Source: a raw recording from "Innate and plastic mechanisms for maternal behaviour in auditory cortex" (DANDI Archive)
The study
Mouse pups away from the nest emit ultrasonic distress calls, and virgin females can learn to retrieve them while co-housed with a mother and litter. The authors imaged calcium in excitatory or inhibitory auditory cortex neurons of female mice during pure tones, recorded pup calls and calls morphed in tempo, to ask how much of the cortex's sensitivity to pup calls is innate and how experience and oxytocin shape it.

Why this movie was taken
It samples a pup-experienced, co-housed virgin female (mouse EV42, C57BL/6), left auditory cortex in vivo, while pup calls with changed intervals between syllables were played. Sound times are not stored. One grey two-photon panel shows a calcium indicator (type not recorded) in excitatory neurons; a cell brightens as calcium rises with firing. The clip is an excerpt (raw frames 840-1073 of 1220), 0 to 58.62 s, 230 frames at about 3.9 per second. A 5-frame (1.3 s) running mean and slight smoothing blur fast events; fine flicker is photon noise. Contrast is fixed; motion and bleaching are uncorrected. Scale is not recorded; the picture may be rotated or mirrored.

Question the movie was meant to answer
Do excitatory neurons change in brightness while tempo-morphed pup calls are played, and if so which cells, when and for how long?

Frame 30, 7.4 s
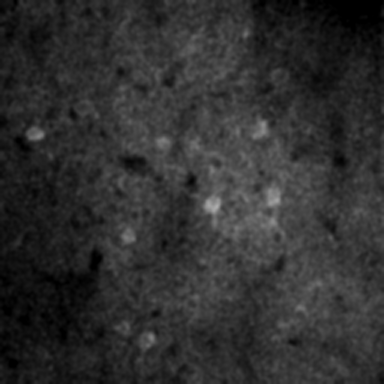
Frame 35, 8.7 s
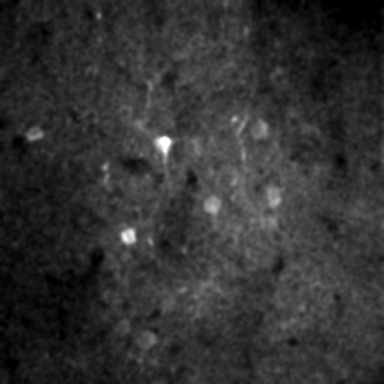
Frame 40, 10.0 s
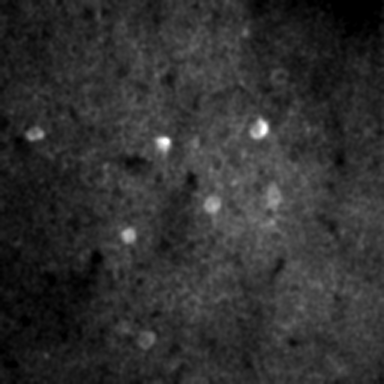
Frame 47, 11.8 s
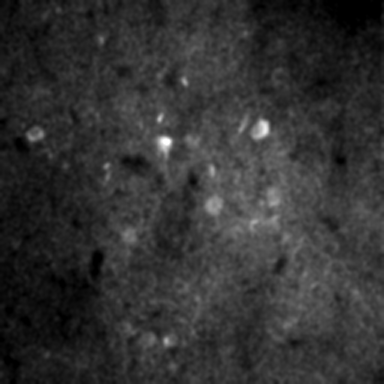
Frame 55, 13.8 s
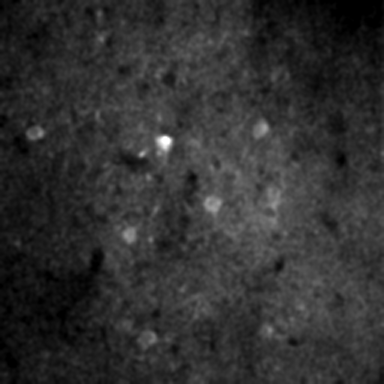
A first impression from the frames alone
One neuron tends to fire in the gaps between network waves. Seen: the third neuron is brightest as the first pair fades (10-12 s), in the quiet spell (28-30 s), near 36.6 s and near 46.8 s, and is faint while others peak at 21.8-24.6 s and 39.7-43.5 s. The burst at 56.3-56.8 s is an exception, since it falls within a wave. Established: recurrent inhibition can suppress some excitatory cells while others fire. Inference: this cell may be suppressed by waves and released after them, or may prefer another part of the sound.

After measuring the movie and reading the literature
Neuron does not fire between network waves
A brain cell in a mouse's hearing cortex that seemed to fire in the gaps between bursts of group activity turned out, when measured, to be just as active during those bursts, with no detectable sign of being silenced by them.

The first reader saw a crescent-shaped neuron glow as two neighbours faded and again in quiet spells, and proposed that network waves hold it down and then release it.

The cell and the listed bright moments are real. After undoing display gamma, correcting motion and subtracting neuropil, it peaks at 10.2, 28.7, 36.6 and 46.9 s with neuropil at or below its middle range. The biggest burst crosses half height about 1.2 s after two neighbours.

The tendency fails on counting. Four of eight peaks lie inside waves, and only one of those was noted. Around 11 neuropil peaks the cell is brighter than in 98% of circular shifts, with nothing unusual in the following seconds. Lag-zero correlation is +0.14 with neuropil and +0.06 with the other neurons, both within chance. It does not sink below its floor in waves. This meets the refutation condition the first reader wrote, within the excerpt. Power is limited: an injected dip of 600 units was detected in 18 of 19 copies, one of 300 in 10 of 19, so weak or occasional suppression is not excluded.

The same cell was retested in two other clips of this mouse: gap firing repeats in neither. Its correlation with the other cells is lowest, second lowest and lowest of 11. That suggests weak coupling, but against this it is significantly coupled to neuropil in one of the three clips (+0.52), and sparse bursts alone can lower correlation. I therefore hold the soloist label only slightly more likely than not, and claim it for this one cell only. Across 92 spots in six movies, two were significantly negative, as chance predicts.

Could processing have produced it? The 1.3 s running mean blurs short gaps and delays, and could hide brief suppression; it cannot move peaks from waves to gaps several seconds away. Fixed contrast saturates a few soma pixels at peaks. The excerpt holds only 234 of 1220 raw frames, so a gap tendency elsewhere in the recording is untested. One optical plane cannot show cells above or below it. Focus does not explain the trace.

What is seen is brightness in one neuron. Inhibition, release and sound preference are untested, because sound times are not stored. Nearest opened paper: PMC6557841, which already shows soloists and choristers among pyramidal cells in visual cortex; nothing new is left. The source paper could not be opened. The gap-firing pattern is best read as a chance selection of moments.

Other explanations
1. Suppression by waves, then release (first reader), about 3%. FOR: the 10.2 s burst crossed half-rise about 1.2 s after B and D; peaks at 36.6 and 46.9 s in low neuropil; at its floor at 42.5-44 s. AGAINST: brighter than chance around waves (98% of shifts lower), no rebound, no dip below floor, four of eight peaks in waves, no repeat. POWER: injected dips of 600, 400, 300 and 200 units were detected in 18, 15, 10 and 6 of 19 shifted copies (2 of 19 with none injected). Large steady suppression would probably be seen; weak or occasional suppression is not excluded.
2. Ordinary positive coupling diluted by sparse bursts, about 35%. FOR: above-chance wave-triggered brightness in this clip, significant neuropil coupling in rec_15980584. AGAINST: none seen in rec_15980587. This competes with the soloist label, not with the absence of gap preference.
3. Preference for a different call variant or part of the sound: could coexist with either; the file name lists three morphs, but the needed test, alignment to sounds, cannot be run.
4. Focus drift or light from neighbours, about 5%. AGAINST: r = -0.08 with image similarity, -0.11 with soma I; sharp outline when bright.
5. Neuropil over-subtraction making a false negative link: real for faint cell H (+0.46 raw, -0.48 subtracted), not for C3, which stays positive.

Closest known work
Nearest: PMC6557841 (opened), two-photon imaging in mouse visual cortex; pyramidal cells range continuously from weakly coupled soloists to choristers. Same: nearby excitatory cells differ in coupling. Differs: visual cortex, spontaneous activity, many cells. Nothing in the present cell is left as new beyond the brain area, and one cell cannot establish that.
PMC7224697 (opened): wide spread of population coupling among about 15,000 excitatory cells in visual cortex, citing Okun et al. 2015. Similar measure; different area and aim.
PMC13725235 (opened): offset responses are common in auditory cortex. Relevant to gap firing only with sound times.
Okun et al. 2015 (tried as PMC4449271, id recalled from memory; not available): a lead only.
PMC5955878 (abstract only): most visual cortex cells reduce activity in absence seizures; a different state.

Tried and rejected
Lagged correlations with neuropil and with leave-one-out population mean; deconvolved traces (main clip, C3 with neuropil r +0.17, 92% of shifts lower); peak-phase test; removal of large bursts; neuropil coefficients 0-1.3; floor in and out of waves; wave-triggered brightness at three windows; ranking among 11 cells in three clips; injected suppression and coupling for power; survey of six movies. None showed gap preference. My first draft read the negative 3-4 s lag as evidence against rebound; it is within chance and is no longer used so. My first power check used unmatched controls and was replaced. No duplicate frames.

